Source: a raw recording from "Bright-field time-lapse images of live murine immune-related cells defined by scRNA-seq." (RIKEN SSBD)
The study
The depositors filmed single live mouse cells without labels, isolated them with an automated cell picker and profiled each by single-cell RNA sequencing, which gave its type. One set covers three cell lines (T cell, leukemia, hematopoietic progenitor); the other covers primary blood CD4+ T, CD8+ T and B cells.

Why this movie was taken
It is one recording of many in a collection pairing bright-field movies with sequencing-defined cell types, and was not chosen for any event. It shows one cell assigned to the leukemia line; the three lines were apparently imaged as a mixture (inferred from the file name). Single greyscale transmitted-light panel, one focal plane, Nikon Ti2-E, 20x objective; brightness is optical contrast and depends on focus, not a reporter. 30 frames, 1 min apart, 0 to 29 min. The field is 32 x 32 µm, enlarged 4x from 100 x 100 px (0.08 µm per pixel as shown), with fixed contrast and no frames dropped or averaged. The crop appears re-centred on the cell, so travel across the dish cannot be read. No treatment or stimulus is recorded; medium, temperature and substrate are unknown.

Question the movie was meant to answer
What do the outline, size and internal texture of this cell look like, and do they change over 29 minutes?

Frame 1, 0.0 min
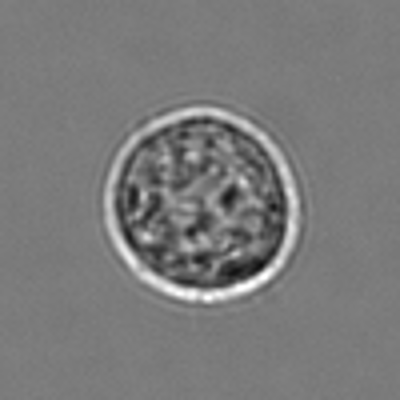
A single mouse leukemia-line cell, identified afterwards by its own transcriptome, sits rounded and alone, as non-adherent blood-lineage cells usually do when nothing pulls them flat. In such cells, contractile actomyosin beneath the plasma membrane holds the surface under tension against internal pressure, so the resting shape is close to a sphere. Local weakening of this cortex can produce blebs, and directed actin assembly can produce protrusions. Here the outline is smooth and nearly circular, about 14-15 µm across including part of the bright refractive rim, with no bleb, protrusion, uropod or cleavage furrow, so the cortex appears evenly tensed and the membrane intact.

The interior is coarsely mottled, with several dark bodies, one right of centre and others near the periphery, and a darker patch under the lower right edge. Organelles, vesicles and chromatin all bend light and could contribute; without a label I cannot assign them, and no nuclear border is clear. In many leukemia lines a large nucleus fills most of the cell, so some of this texture is probably nuclear. A mitotic cell would also be round, but I see no convincing chromosome plate.

With no recorded stimulus, the movie tests whether this cell holds its size, shape and internal arrangement over 29 minutes.

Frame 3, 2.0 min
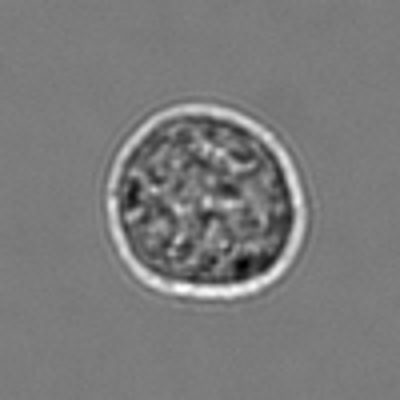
The cell keeps nearly the same size while much of its contents reshuffles within a minute, so the interior is mobile beneath a stable, intact boundary. Roughly a third of the mottled pattern still carries over from one minute to the next, but most single granules cannot be followed. Motor-driven organelles in other cells can cross micrometres in seconds, and random stirring by an active cytoplasm adds to this; either could act here. Structures leaving the single focal plane, or slow rolling of the unattached cell, would also rewrite the texture. The dark body beside one flank, for example, blurs at 1 min and is distinct again at 2 min, so I would not call that loss and re-formation.

The dark patch against the lower edge persists and looks more compact, which argues against a large roll. By 2 min the outline has gently flattened along this lower side and one upper shoulder, probably from slightly uneven cortical tension, though a small tilt could do the same. No bleb or protrusion forms.

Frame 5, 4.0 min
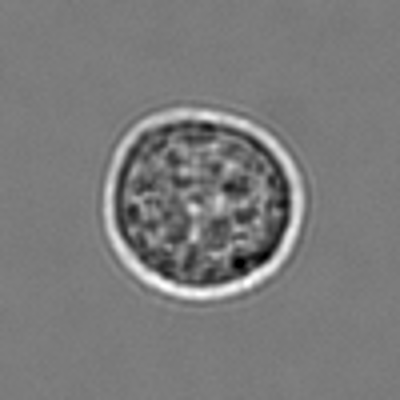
The cell keeps adjusting its shape by small amounts without changing size, which suggests a cortex whose tension balance shifts over a minute or two. The lower-side flattening has rounded out by 3 min, while the upper right shoulder straightens with a slight kink; by 4 min the kink has smoothed, leaving a gently oblique contour. In other cells, cortical actin typically turns over within a few tens of seconds [PMC6080608], so local myosin pull could rise and relax on this timescale. A small tilt remains possible. Nothing bulges out or travels as a sustained wave.

Inside, much of the mottling changes each minute, but what can be matched swings anticlockwise by roughly 9° between 3 and 4 min. The dark body near the lower right edge barely moves and persists as a compact spot with an arm along the cortex, so this is not a rigid turn of everything in the cell. It is probably a larger or more firmly held organelle cluster, its identity unknown. The left-flank body, compact at 3 min, is fainter at 4 min, perhaps leaving focus.

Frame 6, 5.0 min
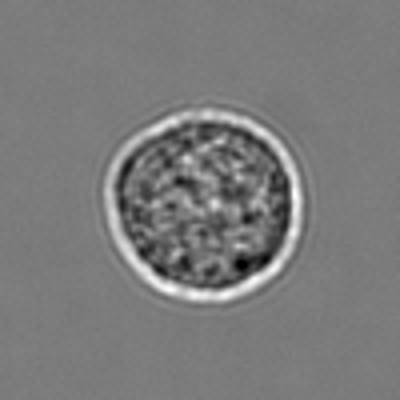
The site of flattening has switched shoulders, which fits a cortex whose tension is rebalanced locally rather than a cell rolling with a fixed shape. The upper left contour, smoothly curved a minute ago, is now nearly straight with a faint dip near the top, while the oblique upper right side has rounded out. In-plane rotation could not carry one flat facet to the other shoulder and leave the dark lower right body and its cortical arm in place, as they are here. Probably myosin pull or cortical stiffness rose on one side and eased on the other; a slight tilt is still possible. One interval cannot show whether the flattening travelled along the cortex or arose separately. Overall diameter is unchanged, so I see no sign of net swelling or shrinkage.

The remaining mottling is again largely rewritten and the left-flank body is no longer distinct, whereas the lower right body has now outlasted several such reshuffles, strengthening the case that it is large or tethered.

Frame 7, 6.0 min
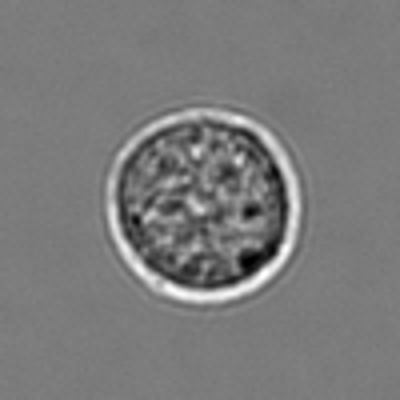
The cell relaxes its upper left flattening within a minute, and the upper right shoulder straightens slightly again, as it did at 3-4 min. Return to an earlier site fits local tension that rises and falls better than one flat facet moving steadily around the cell, though small tilts could still contribute. The cell is marginally narrower across and no shorter, too small a difference to call a volume change. A faint interruption in the lower left rim could be a tiny surface irregularity or an adjacent particle; it does not bulge.

The contents turn together by about 8° anticlockwise, while the outline does not clearly follow. The lower right body slides about 0.7 µm along the cortex away from the bottom, and the dark body right of centre shifts in the same sense. The cytoplasm, or the cell interior with its cluster, is therefore probably swivelling slightly beneath a cortex that reshapes separately. The body also looks broader and merges with its cortical arm, perhaps as more organelles gather there or as more of the cluster enters focus. A compact dark spot is again present at the left flank; if it is the earlier body, it had probably left focus rather than dispersed.

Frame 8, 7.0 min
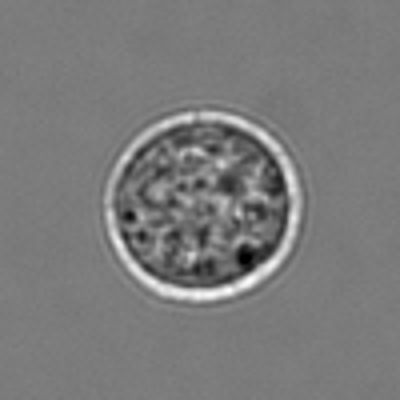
The cell rounds up again along its upper right shoulder, while its lower right side flattens slightly, as if cortical tension eases in one place and rises in another. The cell is marginally wider and shorter, reversing the small narrowing at 6 min, so these changes look like fluctuation about a fixed size rather than net swelling or shrinkage. The lower left rim is continuous again, so the earlier interruption was transient or a passing particle, not lasting damage. A faint nick now crosses the rim at the top, without any bulge.

Inside, the lower right body is compact and round again and its cortical arm has faded. Its broadening at 6 min was therefore brief, which fits part of the cluster passing through focus better than steady organelle accumulation. The left-flank spot persists. The body right of centre has given way to a patchy, ring-like texture, so its stability was short-lived, through either rearrangement or defocus.

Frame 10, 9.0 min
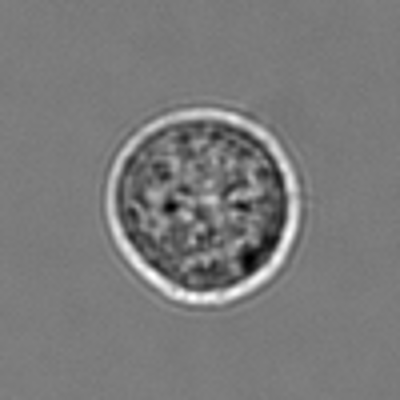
The cortex keeps redistributing its tension over about a minute. The upper right shoulder straightens and dips slightly at 8 min, then partly smooths by 9 min. The lower left flank now straightens in turn, leaving the bottom more tightly curved, while the lower right flattening has rounded out. The upper right shoulder has now straightened repeatedly, so cortical pull or stiffness may be recurrently higher there, though small tilts could contribute. The cell is slightly taller and narrower, within its earlier fluctuation, so I see no net volume change. The nick at the top is gone by 8 min and no bleb forms.

The lower right body swings about half a micrometre away from the bottom at 8 min and back at 9 min, and the rest of the contents rock by a few degrees in the same sense each time. It therefore moves largely with the interior rather than on its own. Its arm along the cortex returns and darkens by 9 min, a second reversible broadening that favours a cluster shifting through focus over steady organelle accumulation. The left-flank spot gives way to smaller, fainter ones. A body left of centre, blurred at 8 min, is sharp at 9 min in nearly the same place, so it probably came into focus there rather than moving in from the flank.

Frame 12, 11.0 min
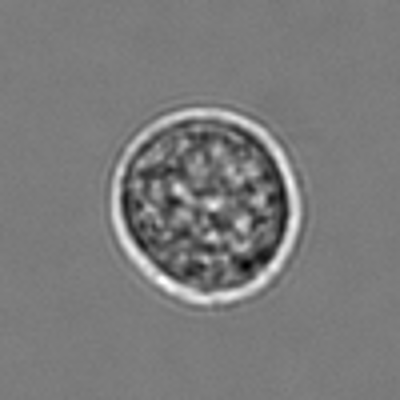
The cortex now holds one flattening longer than before while others come and go. The lower left flank, straightened at 9 min, is still straight at 10 and 11 min. At 10 min both upper shoulders and the lower right side flatten too, giving a faintly four-sided outline, but these mostly round out by 11 min. Several sites flattening together is hard to explain by in-plane rotation. It probably reflects patchy cortical tension or stiffness, with the lower left patch relaxing more slowly, though a tilt or light contact with the substrate could contribute. A small notch in the rim at the bottom at 11 min has no bulge, and size stays close to its earlier range.

Inside, the contents hold nearly still to 10 min, when an unusually large share of the mottling can still be matched, and then turn together by about 9° clockwise to 11 min. The lower right body turns with them, sliding about 0.8 µm toward the bottom as its cortical arm reappears, while the straight lower left flank stays where it was. The interior therefore probably swivels beneath this part of the cortex. The body left of centre keeps its place at 10 min, then fades, while the dark pair of bodies right of centre is lost within the first minute, so contents still differ in mobility or depth.

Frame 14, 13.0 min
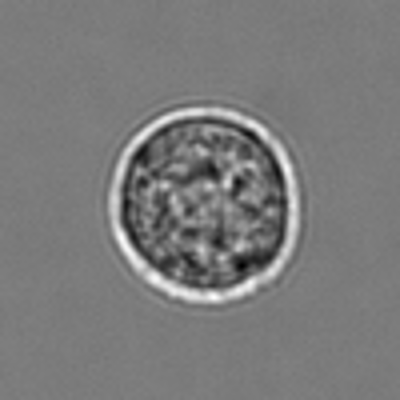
The cortex is again uneven, and its surface now looks slightly rougher along the lower side. The lower left flank stays fairly straight at 12 min and bows outward a little by 13 min, so this slower-relaxing patch probably loosens too. The right flank then straightens, the lower right edge flattens with a small kink, and the upper right shoulder dips at a site used repeatedly before. Fine beading along the lower rim could be small membrane folds or ruffles, though particles or focus could mimic them. No bleb grows, and diameter is unchanged.

The lower right body keeps its cortical arm through all three frames, longer than in earlier episodes, so the cluster may be settling in focus or lying more fully along the cortex. A second compact body near the bottom at 12 min breaks into looser patches by 13 min. Dark bodies above and right of centre hold their approximate places from 12 to 13 min, the upper one broadening into an arc, while finer mottling is rewritten around them.

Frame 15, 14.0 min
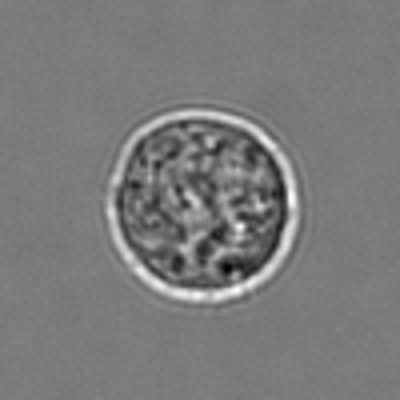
The cell smooths its lower surface within a minute, so the beading at 13 min was short-lived and gives no sign of developing blebs or progressive membrane damage. The lower right kink rounds out too, probably as local cortical tension evens, although a slight focus change could also soften fine folds. The upper right shoulder stays oblique, the left rim gains a faint kink, and diameter is essentially unchanged.

The interior turns as a whole by about 11° clockwise in the focal plane. The lower right body shifts about 0.8 µm along the cortex toward the bottom, trailing its dark arm, and the mottling on the right, upper and left sides turns in the same sense by a similar angle. The cluster is thus mostly carried with the contents, and separate transport need not be invoked. Whether the cortex turns too is unclear, since the outline is too round to say. Rolling of the unattached cell or a swirl of the cytoplasm could drive this. The arc above centre and the body right of centre are no longer distinct, through rearrangement or defocus.

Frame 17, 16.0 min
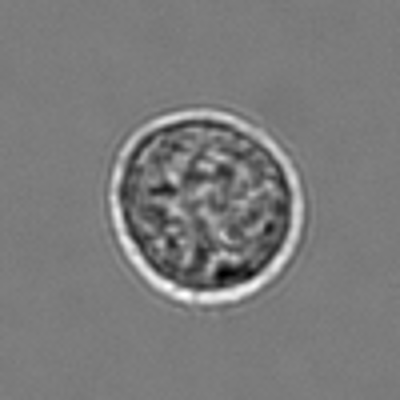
The cell makes one of its clearest shape changes so far, then partly relaxes it. At 15 min the lower left flank pulls nearly straight and ends in a blunt corner near the bottom, while the upper right shoulder also stays oblique. By 16 min that corner has rounded and the flank bows out slightly, whereas the shoulder remains straight with a shallow dip. Both sites have flattened before, so cortical pull or stiffness probably recurs there, though tilt or light substrate contact could help. The blunt corner does not grow into a bleb or protrusion, and diameter stays close to its earlier range.

The lower right cluster loosens and fades at 15 min, then appears darker and broader along the cortex at 16 min, consistent with material returning to focus or regrouping. Its darkest part has moved nearly a micrometre farther toward the bottom since 14 min, and the other contents turn clockwise by roughly 8° over the same two minutes, so the slow swivel of the interior continues. The flat lower left side does not move with it. Elsewhere much of the mottling is again replaced.

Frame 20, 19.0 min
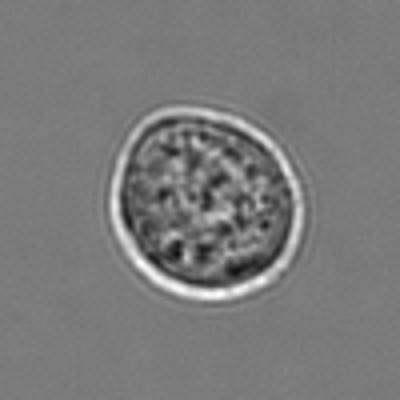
The cell rounds up by 17 min and then makes its strongest change of overall shape so far, again without net swelling or shrinkage. At 17 min the lower right side is pulled nearly straight beside the dark cluster. By 18 min the cell is already lengthening between its upper left and lower right, and by 19 min it measures about 16.4 by 14.7 µm, against 15.9 by 15.1 µm at 17 min. The upper right shoulder then forms a long oblique facet with a shallow dip near the top, the upper left flank is straighter, and a blunt corner lies between them. Cortical contraction on both sides probably shifts cytoplasm into this less tense corner. It has no neck and excludes no granules, so I would not call it a bleb. The rim also thins along the top, so a tilt could contribute.

The lower right cluster stays along the cortex, and a small body near the right flank holds its place in all four frames, so there is little net in-plane turning while the shape changes. A streak left of centre persists to 17 min, then is lost as much of the surrounding mottling is replaced; a compact spot near its old site at 19 min may be the same material back in focus.

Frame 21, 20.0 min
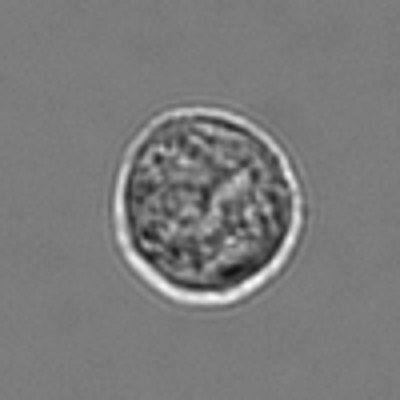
The cell begins to relax one blunt corner while another forms, as expected when cortical tension shifts around a nearly constant volume of cytoplasm. The upper left corner formed at 19 min shrinks but is still present, standing out by about 0.5 µm instead of 0.7 µm and now bounded by an oblique edge, while both lower flanks straighten and meet in a blunt bottom. The upper right facet partly rounds, leaving a small kink where it joins the right flank. The cell is slightly narrower and taller, so there is no sign of net swelling. Contraction of the lower cortex on both sides probably shapes the new corner, though tilt could contribute. It has no neck or clear zone that would suggest a bleb.

Inside, the lower right cluster stays by the cortex, darker and more compact. Dark bodies near the centre and toward the upper right shoulder also nearly keep their places, which argues against a large roll. Between them a pale oblique band appears, possibly granule-poor cytoplasm or a nuclear fold entering focus; one frame cannot tell. The paired lower left bodies shrink or fade as the mottling around them changes.

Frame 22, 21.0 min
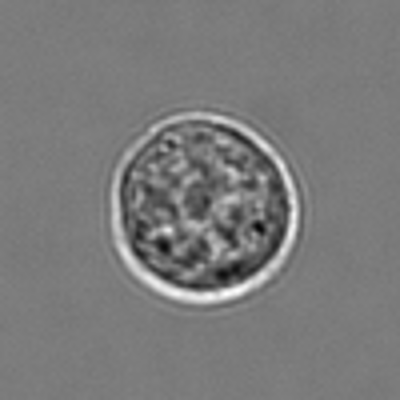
The cell relaxes its lower cortex within a minute and rounds off the blunt bottom, so that corner was another brief imbalance of tension, not the start of a protrusion. The upper right shoulder straightens again, and the upper left edge stays oblique with a shallow kink, leaving a gently rounded top between them. The cell is slightly shorter and about as wide, reversing the lengthening at 20 min. Its outline, about 15.1 µm across on average, is now the smallest so far and 2-3% below the first minutes. The rim has thinned in parallel, so a small loss of volume cannot be told from a change of focus or tilt.

Inside, the pale oblique band has broken up, so it was probably a passing arrangement of cytoplasm or a focus effect; its brevity weakens the nuclear-fold idea. A dark oval patch with a paler surround now lies near the centre, too ill-defined to call a nucleolus or vacuole. Compact bodies become distinct at the lower left and near the right flank, by gathering or by entering focus. The lower right cluster stays beside the cortex but resolves into two adjoining spots, suggesting it contains more than one organelle.

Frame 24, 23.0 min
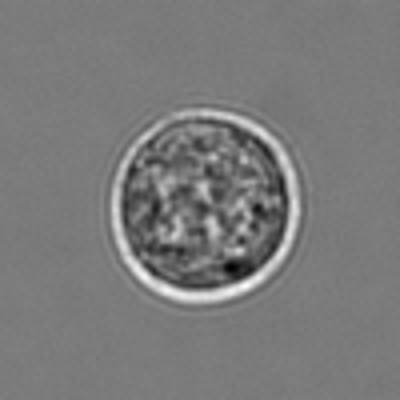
The cell evens out its cortical tension again. By 22 min the upper left kink is gone and the oblique upper right shoulder has largely rounded out, while the lower left flank straightens slightly. By 23 min that flank is rounder and the upper left edge flattens shallowly. Size is unchanged, and a faint break in the right rim at 22 min closes without a bleb, so it gives no sign of lasting membrane damage.

Inside, the oval patch near the centre is lost within a minute, and a dark patch with a pale surround just right of centre at 22 min is equally brief, so neither behaves like a stable nucleolus or vacuole. A dark strip lines the straightened lower left cortex at 22 min, then fades, perhaps material briefly pressed there or passing through focus. The lower right cluster regroups into one darker body with an arm. The right-flank body holds its place to 22 min, then, if it is the same one, shifts about 1 µm upward; the cluster moves less in the same rotational sense, so a slight turn plus independent organelle movement is possible.

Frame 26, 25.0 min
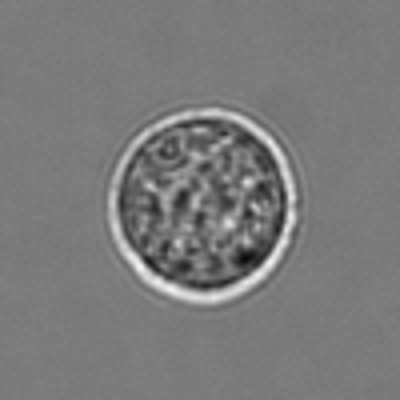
The cell keeps shifting cortical tension from place to place and, in the last minute, turns slightly in the focal plane. By 24 min the upper left flattening has rounded out, while the right and lower left flanks straighten and leave a blunt corner at the upper right. By 25 min that corner is drawn into an oblique facet at the upper right shoulder, and the lower left flank dips slightly. A small kink in the right rim shows no bulge, so I see no bleb, and size stays within its recent range.

The lower right cluster loosens along the cortex at 24 min, then is compact again about 1.5 µm farther from the bottom, roughly undoing its earlier shift. Most of this comes between 24 and 25 min, when the rest of the mottling turns anticlockwise by about 8-10°, a body left of centre shifts in the same sense, and the flat and rounded parts of the outline also match better after such a turn. The unattached cell, or cortex and contents together, therefore probably swivels, and the new upper right facet may partly be the earlier right-flank one carried round. Near the upper left cortex, a faint ring becomes a set of concentric rings, probably diffraction from an out-of-focus granule or vesicle, since rings alone do not show a layered organelle.

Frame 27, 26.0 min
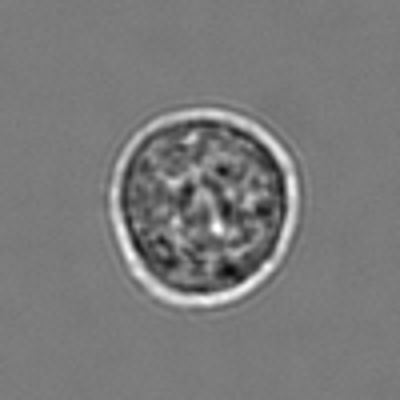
The cell turns in the focal plane while its cortex continues to reshape, this time clockwise by about 18° in one minute. The lower right cluster moves about 1.7 µm along the cortex toward the bottom, and bodies left of centre, above centre, at the right flank and at the lower left shift in the same sense. The straight lower left flank and upper right facet also move with them. Such agreement fits a turn of the unattached cell, or of cortex and contents together, better than separate organelle transport. It also reverses the smaller anticlockwise swivel of the minute before, so the cell rocks rather than spinning steadily one way. Some earlier facet shifts may include turning.

Rotation does not explain everything: the lower right side newly straightens to a small kink, probably through local contraction. Size is unchanged and no bleb forms. The concentric rings vanish within a minute, further weakening a stable layered organelle.

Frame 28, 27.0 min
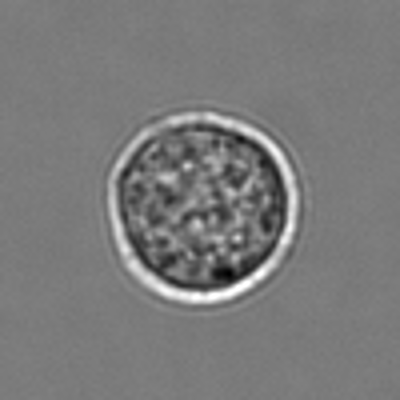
The cell slows its clockwise turn to a few degrees and goes back mainly to local reshaping. The lower left bodies nearly hold their places, the lower right cluster slides less than 0.5 µm farther toward the bottom, and the mottling elsewhere turns about 4° in the same sense. The right-flank body, if matched correctly, moves about 1 µm the same way, more than its surroundings, so some organelle movement is probably added to the turn.

The upper left cortex straightens into an oblique facet ending in a blunt corner on the left flank, probably through locally raised tension, while the lower right kink smooths and the upper right facet rounds. The cell becomes slightly wider and shorter, reversing its previous elongation without net swelling, and no bleb forms.

About half of the mottled pattern carries over from the minute before, more than in most intervals, so the interior is reordered less than usual even though the pale inverted V near the centre is gone and the centre looks finer. A focus shift could account for that finer look, so I would not infer organelle fragmentation. The cluster is darker and compact, still against the cortex.

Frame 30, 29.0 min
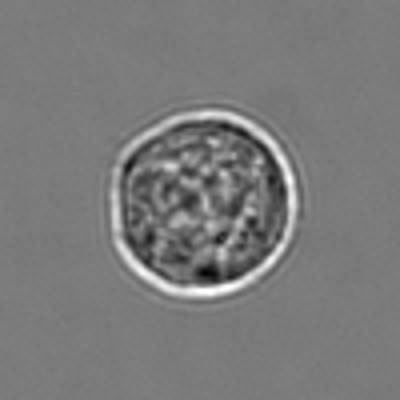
The cortex becomes most angular on one side at the end, probably through uneven actomyosin tension. The lower left edge straightens to a blunt corner near the bottom at 28 min and keeps it. By 29 min the left flank straightens too, meeting the persistent upper left facet, now slightly dipped, at another corner, while the right side stays rounded. These corners hold almost still while the dark cluster slides about 1.4 µm farther toward the bottom over the two minutes. The rest of the contents also keep turning clockwise, by roughly 8°, about half as far as the cluster. The interior therefore probably swivels beneath the cortex, with the cluster running somewhat ahead. Tilt remains possible.

The cell briefly lengthens, then ends at its smallest outline, about 15.0 µm across and roughly 3% below its starting size, with a thinner rim; a small volume loss cannot be separated from focus. No bleb or cleavage furrow forms.

A row of pale spots borders a smoother crescent inside the right flank; an organelle or nuclear edge is possible, but unproven. Over 29 minutes the cell has remained rounded, with restless, rocking contents and local cortical fluctuations but no evident division, migration shape or death.

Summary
This rounded, unattached leukemia-line cell probably holds its shape through a contractile actomyosin cortex acting against internal pressure, as in other animal cells; neither was labelled. It begins nearly circular, about 15.4 µm across including the rim. Local flattenings then form and relax, mostly within a minute or two, consistent with uneven cortical tension around nearly constant contents. The lower left flank flattens most often and stays straight from 9 to about 12 min; the upper right shoulder does so less often. Blunt corners appear at 15, 19 and 20 min, the cell is most elongated at 19 min (about 16.4 by 14.7 µm), and at 28-29 min the left side becomes the most angular of the movie.

Beneath this boundary, only about a third to a half of the mottled pattern carries over from one minute to the next, and little after about 5 min, through organelle motion, focus change or both. The interior also rocks in the focal plane: it swings anticlockwise by about 20° by 8-10 min, back by about 30° by 16 min, briefly anticlockwise again to 25 min, then clockwise by about 30° to the end, 18° of it between 25 and 26 min. One dark cluster beside the lower cortex persists throughout, loosening, regrouping and largely moving with this rocking. No sustained bleb, migratory protrusion, division or death is visible.

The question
The movie answers this partly. It clearly shows a single, near-circular cell with an intact boundary and coarse, granular contents (0, 7, 14, 23 min). The outline changes mildly and mostly reversibly, most clearly at 15, 19 and 28-29 min. Mean diameter falls slightly, from about 15.5 µm over the first ten minutes to 15.2 µm over the last ten and 15.0 µm at the end, but the rim thins in parallel, so no volume loss is established. Texture changes every minute, partly because the contents turn, but its coarse, mottled character and the lower cluster persist. One focal plane without labels cannot identify organelles or the nucleus, or fully separate transport from defocus. A single cell cannot show what is typical of the line: in three other recordings assigned to it, two cells are irregular with large protrusions and one is rounded with small surface projections, so this quiet, smooth form is only one of its states.

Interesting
1. The lower left flank is the flattest part of the outline on average and flattens again and again (9-12, 15-18, 20-21, 25-29 min); the upper right shoulder is a lesser site (3-4, 8, 15, 19 min). The lower left site could mark persistently higher myosin activity, stiffness or light contact with the dish. Confidence is fairly high for the recurrence, low for the cause, since tilt could contribute. Live myosin and F-actin imaging in 3D, with mild ROCK inhibition, would test it.

2. The contents rock in the plane, and the dark cluster follows: it moves about 2 µm away from the bottom by 8 min, about 3 µm back by 16 min, out again by 25 min and about 3.5 µm toward the bottom by 29 min, and the rest of the interior turns in the same sense in most intervals. Between 24 and 26 min the outline appears to turn too, while at other times it does not clearly follow. Rolling of a loose cell, convection in the dish or swirling of cytoplasm beneath the cortex could do this. Confidence is high for the shared turning, low for the driver and for the cluster's identity (lysosomes, lipid droplets or mitochondria are possible). A membrane fiducial with organelle dyes, compared with and without actin or microtubule depolymerization, would separate passive rolling from internal flow.

3. The left side becomes angular at 28-29 min while the rim thins and the outline reaches its smallest size. This could begin polarization, contact or shrinkage, or be another fluctuation. Confidence is low because the movie ends there. Longer z-stacks with a volume marker and a viability dye would decide.

